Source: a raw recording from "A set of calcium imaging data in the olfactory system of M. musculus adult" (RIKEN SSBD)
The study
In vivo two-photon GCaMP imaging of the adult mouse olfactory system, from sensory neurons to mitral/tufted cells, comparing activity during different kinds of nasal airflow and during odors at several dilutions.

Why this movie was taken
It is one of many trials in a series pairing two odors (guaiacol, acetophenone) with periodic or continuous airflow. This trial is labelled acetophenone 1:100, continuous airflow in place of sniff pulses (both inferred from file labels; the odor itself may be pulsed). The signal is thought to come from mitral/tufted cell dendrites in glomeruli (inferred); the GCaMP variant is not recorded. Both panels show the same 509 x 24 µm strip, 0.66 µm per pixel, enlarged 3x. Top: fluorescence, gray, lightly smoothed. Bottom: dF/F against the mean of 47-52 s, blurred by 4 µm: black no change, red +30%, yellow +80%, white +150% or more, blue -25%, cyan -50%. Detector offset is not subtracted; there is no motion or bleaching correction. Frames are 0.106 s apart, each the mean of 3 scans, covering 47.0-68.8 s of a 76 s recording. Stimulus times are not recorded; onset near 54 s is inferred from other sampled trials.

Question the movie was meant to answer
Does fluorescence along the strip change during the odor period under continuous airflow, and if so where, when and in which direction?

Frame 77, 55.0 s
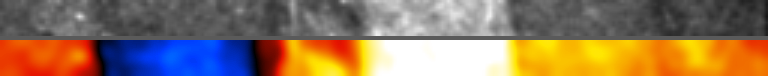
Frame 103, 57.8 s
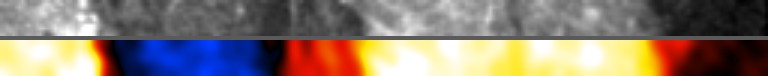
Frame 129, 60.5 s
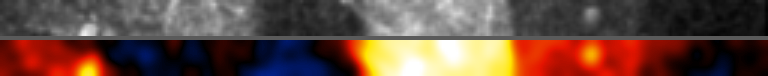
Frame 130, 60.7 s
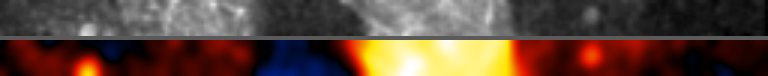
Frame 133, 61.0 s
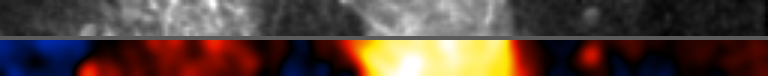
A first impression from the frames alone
Suppression of the bright glomerulus ends and reverses while the slow-starting glomerulus is still above +100%. Seen: the bright stretch falls to about -25% by 55.6-56.2 s, returns nearly to baseline in later pauses, and overshoots to about +15-20% at 61.0-61.9 s while the slow-starting glomerulus stays above about +115%. Its sign follows the rise and fall of the end patch and the odor pulses, not the standing calcium of the slow-starting glomerulus. Inference: simple lateral inhibition scaling with that glomerulus's activity is unlikely. The pulsing end patch, or odor-locked loss of the bright glomerulus's own tonic drive, is a better candidate. The notes do not draw this dissociation.

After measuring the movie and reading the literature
Odor dimming ends while a neighbour stays active
In two recordings of one strip of mouse olfactory bulb, a spot dimmed by an odor recovered and overshot within about a second of the last odor pulse while a neighbouring spot stayed strongly lit, so the dimming does not simply follow that neighbour's lasting glow; its cause was not tested.

The cause was not tested: no sensory terminals were imaged and nothing was silenced. What is seen, in 2 of 2 acetophenone trials of one strip, is a separation in time. A glomerulus that was bright before the odor dims with each pulse, while a neighbour rises and stays high for many seconds. In the main trial the bright one falls to -25%, dips after 10 of 10 pulses, recovers partly in 8 of 9 pauses, and then averages +16% in the second after the odor, with the neighbour at +122%. In the second trial it goes from about -20% to +7 to +9% for three airflow cycles, against baseline cycles of at most +2%.

The projection did not make this. Raw gray values show the same signs, all 36 column blocks of the stretch take part, and motion was at most 0.1 pixel in the main movie. Averaging three scans per frame does limit what can be said about lags.

The decisive comparison concerns the period after the odor. A model fitted up to the end of odor, using the neighbour's calcium, predicts continued suppression; the bright glomerulus rises instead, in both trials (-0.084 predicted, +0.092 seen; -0.110 and +0.039). Inhibition scaling with that sustained calcium is therefore unlikely. During odor the same model fits well, so only the time after odor separates the two.

The first reader's preferred source, the end patch, does worse than first appeared. It explains 72% of variance over the whole window, but 31% within the odor, where the right stretch explains 80%, and its fit barely transfers between trials (0.12, -0.33). Before odor the end and bright stretches are never opposed; in periodic airflow they rise together. A plain odor on/off signal transfers best (0.67, 0.50). A phasic or self-adapting form of the neighbour's own signal is not excluded (0.30, 0.28). No model predicts the main overshoot, which is unexplained.

Reduced sensory drive or fast lateral inhibition would both suit an on/off effect. Airflow modulation in the second trial shrinks from 0.30 to about 0.2 and is 0.33 just after odor, which suits a quickly restored drive, but rhythmic inhibition could mimic it. In three guaiacol movies the bright glomerulus is excited, then falls below baseline while the neighbour is still high; this does not test the acetophenone claim, and inhibition from the neighbour could contribute there.

Nearest opened work, PMC8059884, finds suppressed mitral/tufted calcium rarely with excitatory glutamate and describes prolonged responses; sparse lateral inhibition is also known. What is left as new is this one dissociation, in two trials. The likely source paper could not be read.

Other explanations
1) Inhibition scaling with the slow glomerulus's sustained calcium. Against: predicts the wrong sign after odor in 2 of 2 trials. For, and not to be hidden: up to the end of odor it fits as well as the others (R2 0.75 main, 0.96 in 140). About 0.07. 2) Slow glomerulus acting through its phasic part or through fatiguing inhibition. For: slow minus its own 2-s mean reaches 0.65/0.76 over the whole window, 0.70 within odor, and 0.30/0.28 across trials. Against: thresholded forms transfer badly (-0.30 to -2.21), thresholds were chosen after the fact, no overshoot predicted. Not excluded, about 0.2. 3) The end patch as the specific inhibitor (first reader's candidate). For: R2 0.72/0.88 in the whole window. Against: 0.31 within odor where right gives 0.80; transfer 0.12 and -0.33; end and bright rise together in periodic baselines (r 0.95, 0.99) and are barely related in continuous ones (-0.06 to 0.20), with no negative relation. About 0.1. 4) The right stretch as source: best within odor (0.80) but transfer only 0.28 and 0.03, about 0.15. 5) Odor-locked loss of sensory drive, the reader's other candidate: consistent with on/off behaviour and fast recovery; no terminals imaged; about 0.4. 6) Motion, focus, bleaching or projection artefact: below 0.05; image correlation did fall to 0.89 in early suppression, as expected when contrast changes (inference). Mechanism 2-5 may combine.

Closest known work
Nearest opened: PMC8059884 (opened): glutamate and calcium imaged together in mitral/tufted cells; suppressed calcium almost never occurs with excitatory glutamate (2 of 72 anesthetized, 5 of 92 awake), and prolonged responses that return slowly after odor are described. Same: suppressed, adapting and prolonged glomeruli under one odor. Differs: no neighbour-by-neighbour offset dissociation in the passages read. Left as new: only that dissociation, in 2 trials. PMC6367436 (opened in passages): about 5% of surrounding spots give significant inhibition; same: an active neighbour need not inhibit; differs: light-driven spikes. PMC11908152 (opened in passages): more excitation goes with more suppression across glomeruli; differs: concentration, not offset timing. PMC13116878 (opened in passages): basal glomerular activity partly driven by airflow; differs: no odor suppression in passages read. PMC7335155 (opened in passages): antagonism in sensory neurons, relevant to the sensory rival. PMC4219419 (opened in passages): mitral cell responses change slowly during long odors. PMC4801895 (abstract only): light-mapped inhibition.

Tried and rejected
Motion, dF/F clipping and colour map (gray channel) and slow indicator decay (neighbours decay within about 0.5 s) as artefacts. Raw, thresholded, differentiated and self-adapted slow as predictors. End patch as specific source: rejected after within-odor, cross-trial and baseline tests. Whole-window R2 and pulse lags as evidence of source: traces share a 0.6 s rhythm and fits do not transfer. Guaiacol movies as replicates. My first report called the 140 overshoot small and brief and gave the end patch 0.2; cycle means and transfer tests corrected both.

